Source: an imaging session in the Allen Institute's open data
# Visual responses fall when a running mouse stops to drink

A running mouse sees a picture change. It brakes, licks a spout and gets a drop of water. The new picture goes on flashing, but for the next two seconds the cortical cells that prefer it give only about a third of their usual response. By three seconds they are back. This looks like adaptation, the familiar fading of responses to a repeated stimulus. Yet when the mouse ignores the change and runs on, the same cells hardly fade over those flashes.

In this animal, the strength of the cortical picture followed what the mouse was doing: it fell when the mouse stopped, fastest when it stopped to drink, and stayed halved during rest. The content of that picture stayed stable for an hour, even after the mouse had largely stopped acting on it. All of this comes from one session in one mouse, and the mechanisms offered are interpretations.

## The circuit and the task

The primary visual cortex (V1) receives the eye's signals through the thalamus and exchanges dense connections with its neighbour, the lateromedial area (LM). Excitatory cells carry the output of both. Here 432 of them, expressing the calcium indicator GCaMP6f, were imaged together about 11 times a second for the Allen Brain Observatory. In V1, 50 cells lay 73 µm deep, at the very top of layer 2; 130 lay at 175 µm, in layer 2/3; and 66 lay at 367 µm, around layers 4 to 5. In LM, 120 lay at 175 µm and 66 at 375 µm. Layers are inferred from depth.

The mouse, a male of five and a half months, was head-fixed on a running disc. One of eight natural pictures flashed for 0.25 s every 0.75 s, and a lick just after the picture changed earned water. About one flash in 27 was omitted. The mouse had met these pictures in three earlier sessions, so they were recent acquaintances but no longer new. Five minutes of grey screen came before and after the hour-long task, and a 30-second film, shown ten times, ended the session.

This mouse worked on the run, and its first sign of noticing a change was to brake. On correct detections (hits), its speed had halved by a median of 0.20 s, well before the lick at 0.51 s. It caught 75% of changes in the first 31 minutes and 10% in the last 14.

The cells were selective, as expected. Activity began to rise within about 0.1 s of a flash. Of the 432 cells, 260 responded selectively to the pictures, and two thirds of those had only one picture that drove them to more than half their maximum. About a third were most active just after the picture went off.

Below, a "response" is the fluorescence that a flash adds in the cells preferring that picture, allowing for the glow left by the previous flash. A value of 1 is the response to a much-repeated picture during running. Ranges in brackets are 95% confidence intervals. A second measure, inferred firing events, captures mainly the larger calcium transients.

## 1. Stopping to drink removes about two thirds of the visual response

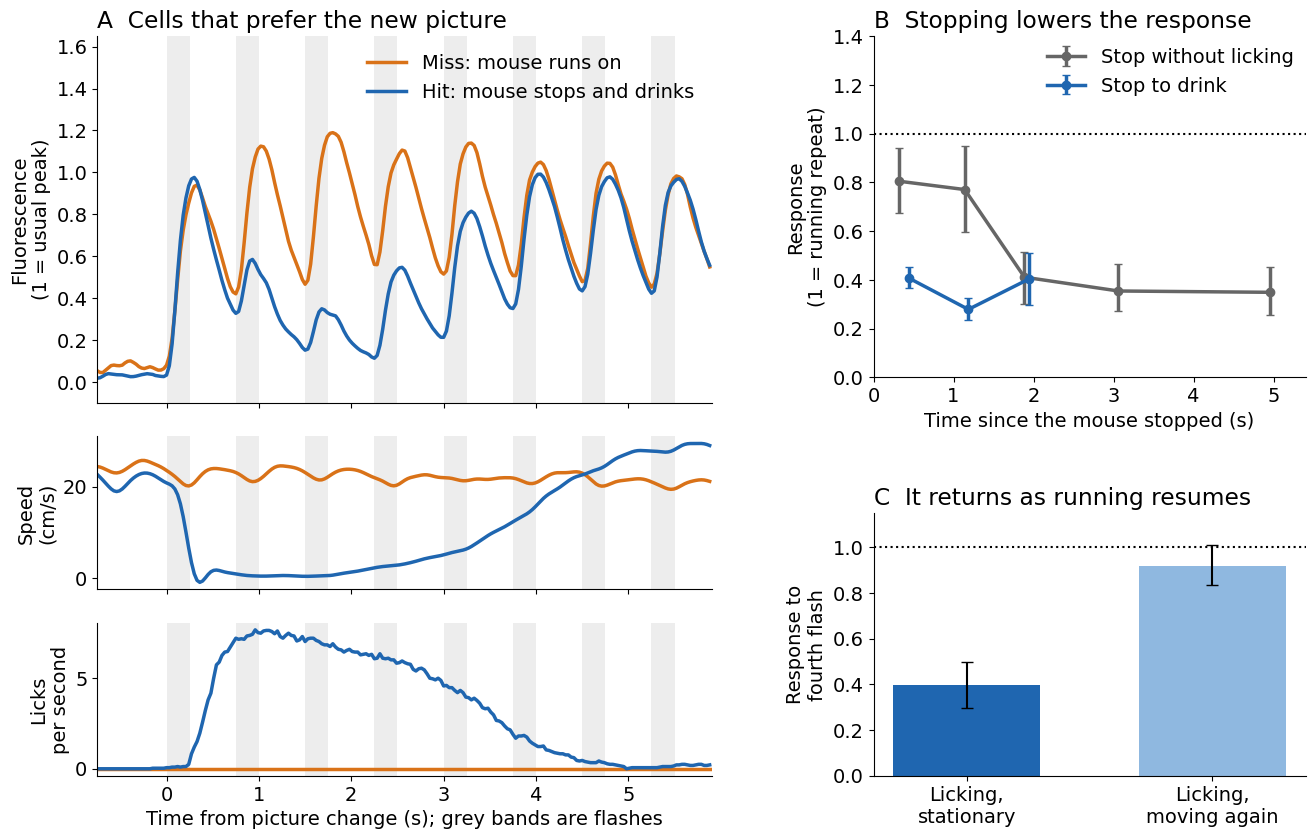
After 105 hits made from a run, the cells answered the second and third flashes of the new picture with a response of 0.37 (0.33–0.41). After 46 misses in which the mouse ran on, they answered the same flashes with 1.20 (1.12–1.29). Inferred events agreed, at 0.27 against 1.37. The trough came 1.5 s after the change. At 3 s the response was back to 0.98, when the mouse was beginning to move again but usually still licking.

The dip was widespread. It showed in 222 of the 260 selective cells and in both areas. Four planes fell to between 0.31 and 0.41, and the most superficial V1 cells fell to 0.54. Only two cells produced significantly more events during drinking, so no large set of reward cells took over.

Much of the dip belongs to stopping. When the mouse halted without licking, the cells held at 0.79 for the first 1.5 s, then fell to 0.37 (0.30–0.47), as low as during a drink. There were 19 such long halts, all in the second half of the hour. Recovery also went with the legs more than the tongue. On the fourth flash of a rewarded picture, cells gave 0.40 if the mouse was licking at a standstill and 0.92 if it was licking just as fast but already moving.

What set a drink apart was how quickly the response fell: to 0.4 about half a second after the stop. Water was not needed for that, since a flash arriving just after the mouse had stopped for an unrewarded lick gave 0.47. Such stops were brief, typically 0.6 s against 2.1 s for a drink, and the response soon returned. A brief brake without a lick left the next response intact, at 1.06. Stopping to lick thus seems to hasten a fall that a long halt brings anyway, and water prolongs the halt.

The brain does shift slightly when the mouse brakes, but the dip was just as deep on the flashes with little displacement (0.36). It persisted with gaze in its usual range (0.31), and the eye stayed as wide open as during running. It appeared both early and late in the hour. The neuropil, the mesh of axons and dendrites around the cells, lost much of its response too, which is hard to explain by cell bodies slipping out of focus.

Electrode recordings in the same task have found that reward-related modulation is mostly suppressive, in 86% of modulated V1 units, although that study could not separate water from licking (Frontiers in Behavioral Neuroscience, 2026, PMC13752079). A plausible mechanism here is that stopping withdraws the arousing input that supports responses during running, and that turning to the spout withdraws it faster or recruits local inhibition. The pupil fits a loss of arousal: it narrowed by 10%, reaching its minimum about one flash after the cells reached theirs. Whether the suppression starts in cortex or is inherited from the thalamus is unknown.

## 2. Rest halves the response

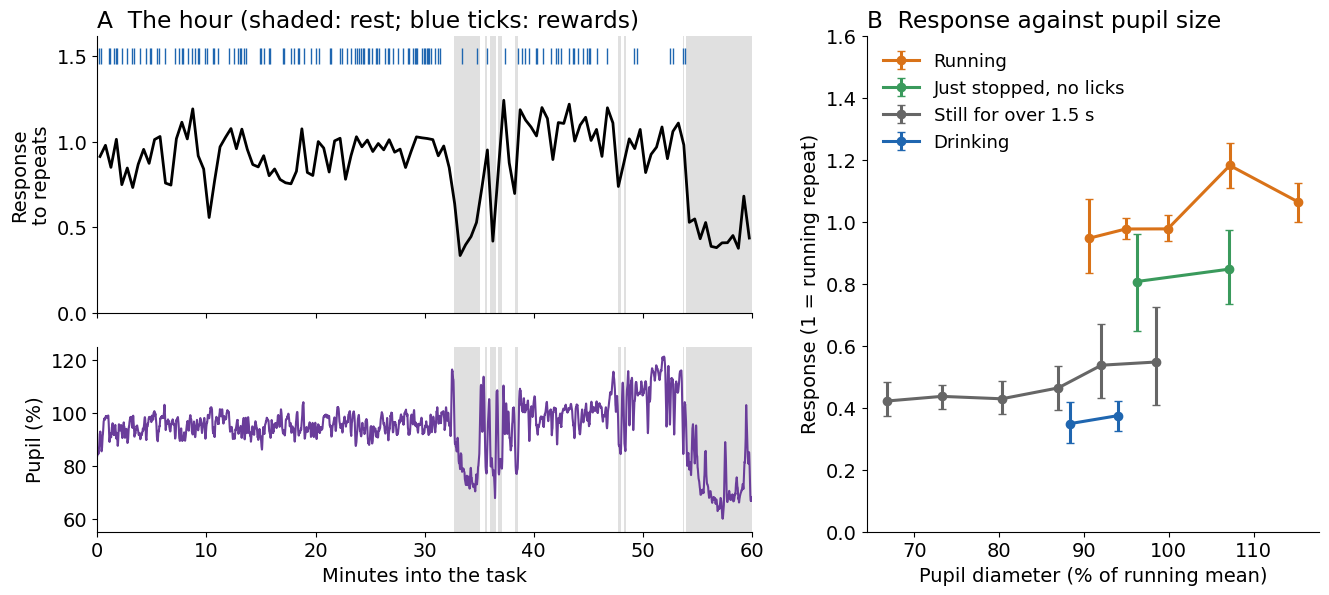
For about nine minutes of the task, mostly in two long spells, the mouse sat still with its pupil about a quarter narrower. Responses fell to 0.49. This was not fatigue of the cells or fading of the indicator. Responses roughly halved during the mid-session rests, recovered fully when running resumed, and halved again in the final rest.

Whether the mouse ran mattered more than how fast. Cells responded alike below 15 cm/s and above 25 cm/s (0.99 and 1.02). A wide pupil could not stand in for running. With the pupil still wide, cells gave 0.83 just after a stop but 0.54 once the mouse had been still for 1.5 s, not far above the 0.42 seen with a narrow pupil. Arousal did leave its own mark. Within rest, cells gave 0.60 while the pupil was widening and 0.40 while it was narrowing. Their fluctuations best matched the size of the pupil about one second later, as expected if a common signal reaches cortex before it moves the sluggish iris.

The weakened population still carried the picture. From a single flash that the readout had not been trained on, the picture could be named correctly 99% of the time during running and, depending on the readout, about 80% during rest and 73% during drinking. Chance is 12.5%. Nor was the scaling uniform: about half the selective cells were significantly weaker at rest, but 18 were stronger. During rest the gaze also drifted and the eye narrowed by about 9%, so an altered retinal image may contribute here.

Other work shows that rapid pupil dilations track noradrenaline-releasing axons in cortex, and the sustained dilations of running track acetylcholine-releasing ones (Reimer and colleagues, 2016, PMC5105162). These inputs are plausible sources of the changing gain. Neither was measured here.

## 3. The top of V1 favours change; layer 2/3 of LM does not

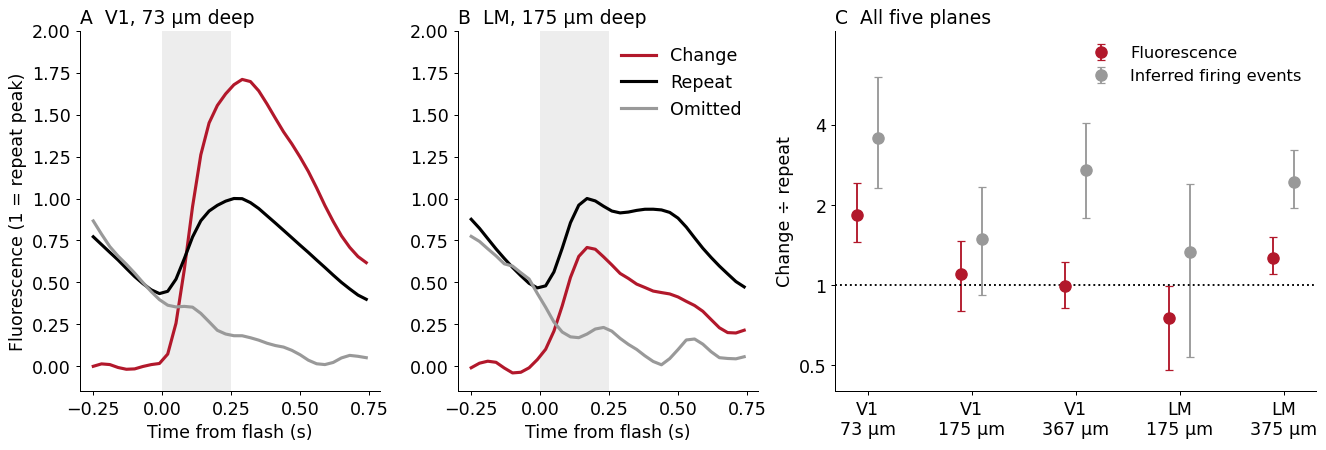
An influential account of this task holds that synapses weaken as a picture repeats. A new picture then drives fresh synapses and stands out by its larger response (Hu and colleagues, 2021, PMC8480767). In this mouse that signal was unevenly distributed.

Responsive cells at the top of V1 answered a change 1.8 times as strongly as a repeat (1.5–2.4). Deep LM cells had a smaller preference, 1.3 (1.1–1.5). V1 cells at 175 and 367 µm had ratios of 1.1 and 1.0. LM cells at 175 µm leaned the other way, at 0.75 (0.48–0.99), although their shortfall arose mostly after the picture went off.

The size of the change signal depends on the measure. Across all selective cells it was 1.15 in fluorescence but 2.1 in inferred events. Events probably exaggerate it, because they undercount steady, repeated activity, while fluorescence may understate a sharp burst. The two measures disagree most about deep V1, which reaches 2.7 in events. They agree on the extremes: the top of V1 favours change most (3.6 in events) and LM layer 2/3 least (1.3, not reliably above 1).

One guess is that the most superficial cells receive more strongly depressing input, whereas recurrent excitation or waning inhibition sustains the LM cells. Cortex would then signal both that a picture is new and that it is still there. Each depth is a single field of view, however, and the superficial result rests on 20 cells.

## 4. The cells keep reporting after the mouse stops answering

Considering only changes met while running, the mouse caught 81 of 109 in the first 31 minutes and 6 of 37 in the last 14. Its cortex showed no matching decline. Responses to changes rose from 1.07 to 1.30, and responses to repeats from 0.94 to 1.13, alongside a widening pupil. There was no net adaptation over the hour. The code also held its form: a readout based on the first 15 minutes named the picture on 99% of running flashes in the last 20.

Errors were not failures to represent the picture. The population identified the new picture on all 81 misses that began during running. In 27 of these the mouse evidently had noticed, since it braked and licked just too late. Changes that it ran straight past did stand out somewhat less. Relative to repeats from the same part of the hour, they gave 1.07 against 1.20 for hits, or 1.5 against 2.0 in inferred events. Only the gap in events remained reliable after allowing for which pictures were missed.

False alarms, licks at an unchanged picture, showed no such link. If the mouse licked because a repeat happened to evoke a change-sized response, those flashes should stand out. They did not: 131 false-alarm flashes gave 0.92, against 0.99 for repeats that the mouse ran past, and events showed no excess either. The flash after an omission drew a lick 33% of the time, against 9% for ordinary repeats, and its response was slightly raised (1.11), as recovery from adaptation predicts. But the response was no larger when the mouse licked than when it did not.

Because changes drove the cells at least as well late as early, the collapse in performance probably arose downstream, perhaps from satiety. False alarms may owe more to the mouse's timing and impulses than to noise in these cells, although a decisive signal in a few unrecorded cells cannot be excluded.

## 5. A few cells become active in the gaps

When a flash was omitted, the population as a whole simply went quiet. About 14 cells, 3% of the total, did the opposite, and together were about three times as active in the gap as during flashes. Half or more lay in V1 layer 2/3. Most climbed gradually, peaking around the time the next picture arrived, and as a group they began the same climb in the ordinary pauses between flashes.

That shape suggests release from picture-driven inhibition more than a timed signal of surprise. Similar ramps are well known in VIP inhibitory cells viewing familiar pictures (Garrett and colleagues, 2020, PMC7043888). Electrode recordings likewise find visual cortical firing that ramps straight through an omission without marking the missing onset (Science Advances, 2025, PMC12094227). A small minority of excitatory cells here appears to share that behaviour.

## 6. Cells driven by the same picture fluctuate together, but weakly

During steady running, cells varied almost independently from one flash of a picture to the next. With speed, pupil, gaze, brain motion and slow drift accounted for, two cells in one plane had an average correlation in their events of 0.012 if they preferred the same picture and 0.003 otherwise.

The same rule crossed the border between areas, at 0.008 against 0.002 (p < 0.001 against shuffled preferences). Such pairs cannot be one cell seen twice, and the difference survived full subtraction of the neuropil signal, though at smaller values. Pooled together, the V1 and LM cells preferring a given picture correlated at 0.14, where chance reached about 0.05.

What mattered most, however, was being active together. When the picture on the screen reliably drove both a V1 cell and an LM cell, they correlated at 0.024 if they shared a favourite and almost as well, 0.019, if they did not. When it drove neither, they correlated at 0.003.

These groups did not detectably reassemble without a stimulus. On the grey screen, where the mouse mostly rested, cells produced about 1.5 events a minute, against 3.0 over the whole task and 2.0 in its rests. Like-tuned cells in different planes were then no more correlated than others (p = 0.22), although nine minutes of such sparse activity could hide rare replay. The simplest reading is that a shared fluctuation in gain or visual input moves whichever cells are being driven. Selective connections between like-tuned cells may exist, but these correlations do not require them.

## 7. The film recruits a different set of busy cells

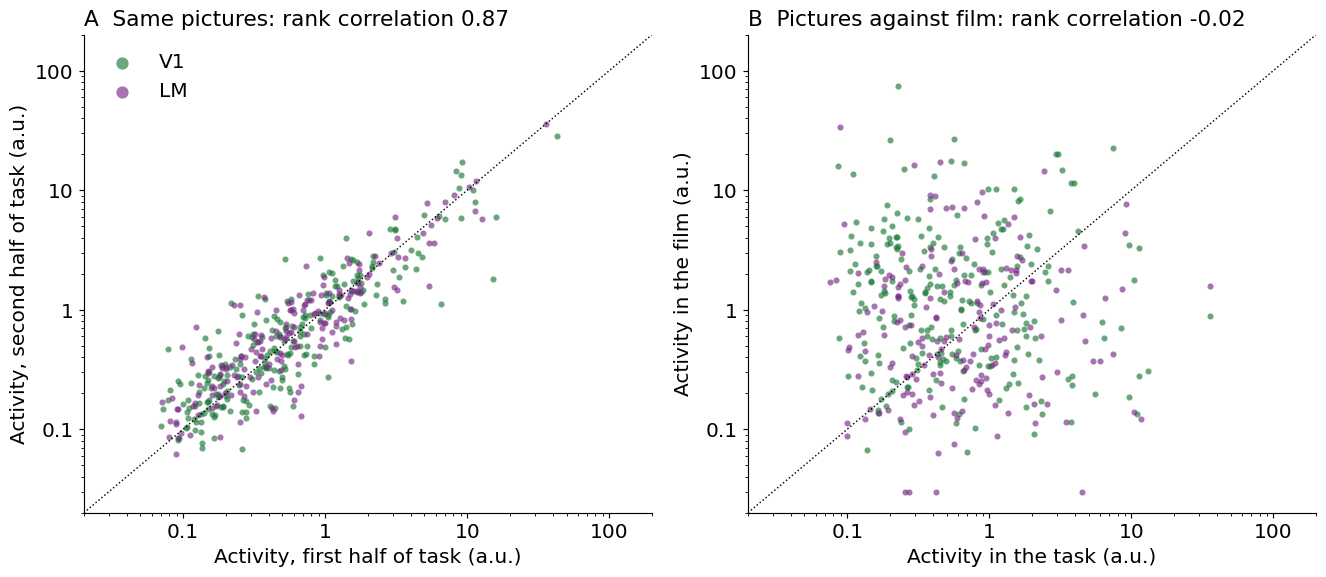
During the task, the busiest tenth of the cells produced 56% of all inferred activity. The ranking was stable, with a correlation of 0.87 between the two halves of the hour. One might conclude that cortex has a fixed active minority and a quiet majority.

The film overturned that ranking. Its activity was just as concentrated, with a tenth of the cells producing 55%, but they were largely different cells. Only 7 of the 43 busiest in the task were among the 43 busiest in the film, where chance gives about 4. Across all cells, the correlation between task and film activity was −0.02. Drift is an unlikely cause, since activity late in the task predicted the film no better. Activity on the grey screen was also a poor guide to activity in the task (0.13).

Cells with no clear preference among the eight pictures were not visually dead. Of those 172 cells, 44% followed the film reliably, as did 42% of the picture-selective cells. V1 gained most from the film. Comparing periods of running, its deep cells were 3.4 times as active as in the task, its layer 2/3 cells 2.5 times and its most superficial cells 1.6 times, against 1.4 and 1.1 in LM. The pupil was wider during the film, so arousal may explain some of the overall rise.

The probable reason for the reshuffle is narrow tuning. Eight still pictures sample very few of the features that cells prefer, and a film adds motion and many new scenes. Only cells that were active at some point could be found at all, which may push the correlation downward. Among those cells, being busy described the match between cell and stimulus more than any fixed trait of the cell.

## What this session suggests

In this mouse, the stimulus determined which excitatory cells were active, and the animal's state scaled their responses two- to threefold. The fastest of these swings came when it stopped to drink, and fell on the flashes just after a change, where it could be mistaken for adaptation. Giving water to a mouse that keeps running, or halting the disc without water, would show how much of the dip belongs to the stop and how much to the drink.

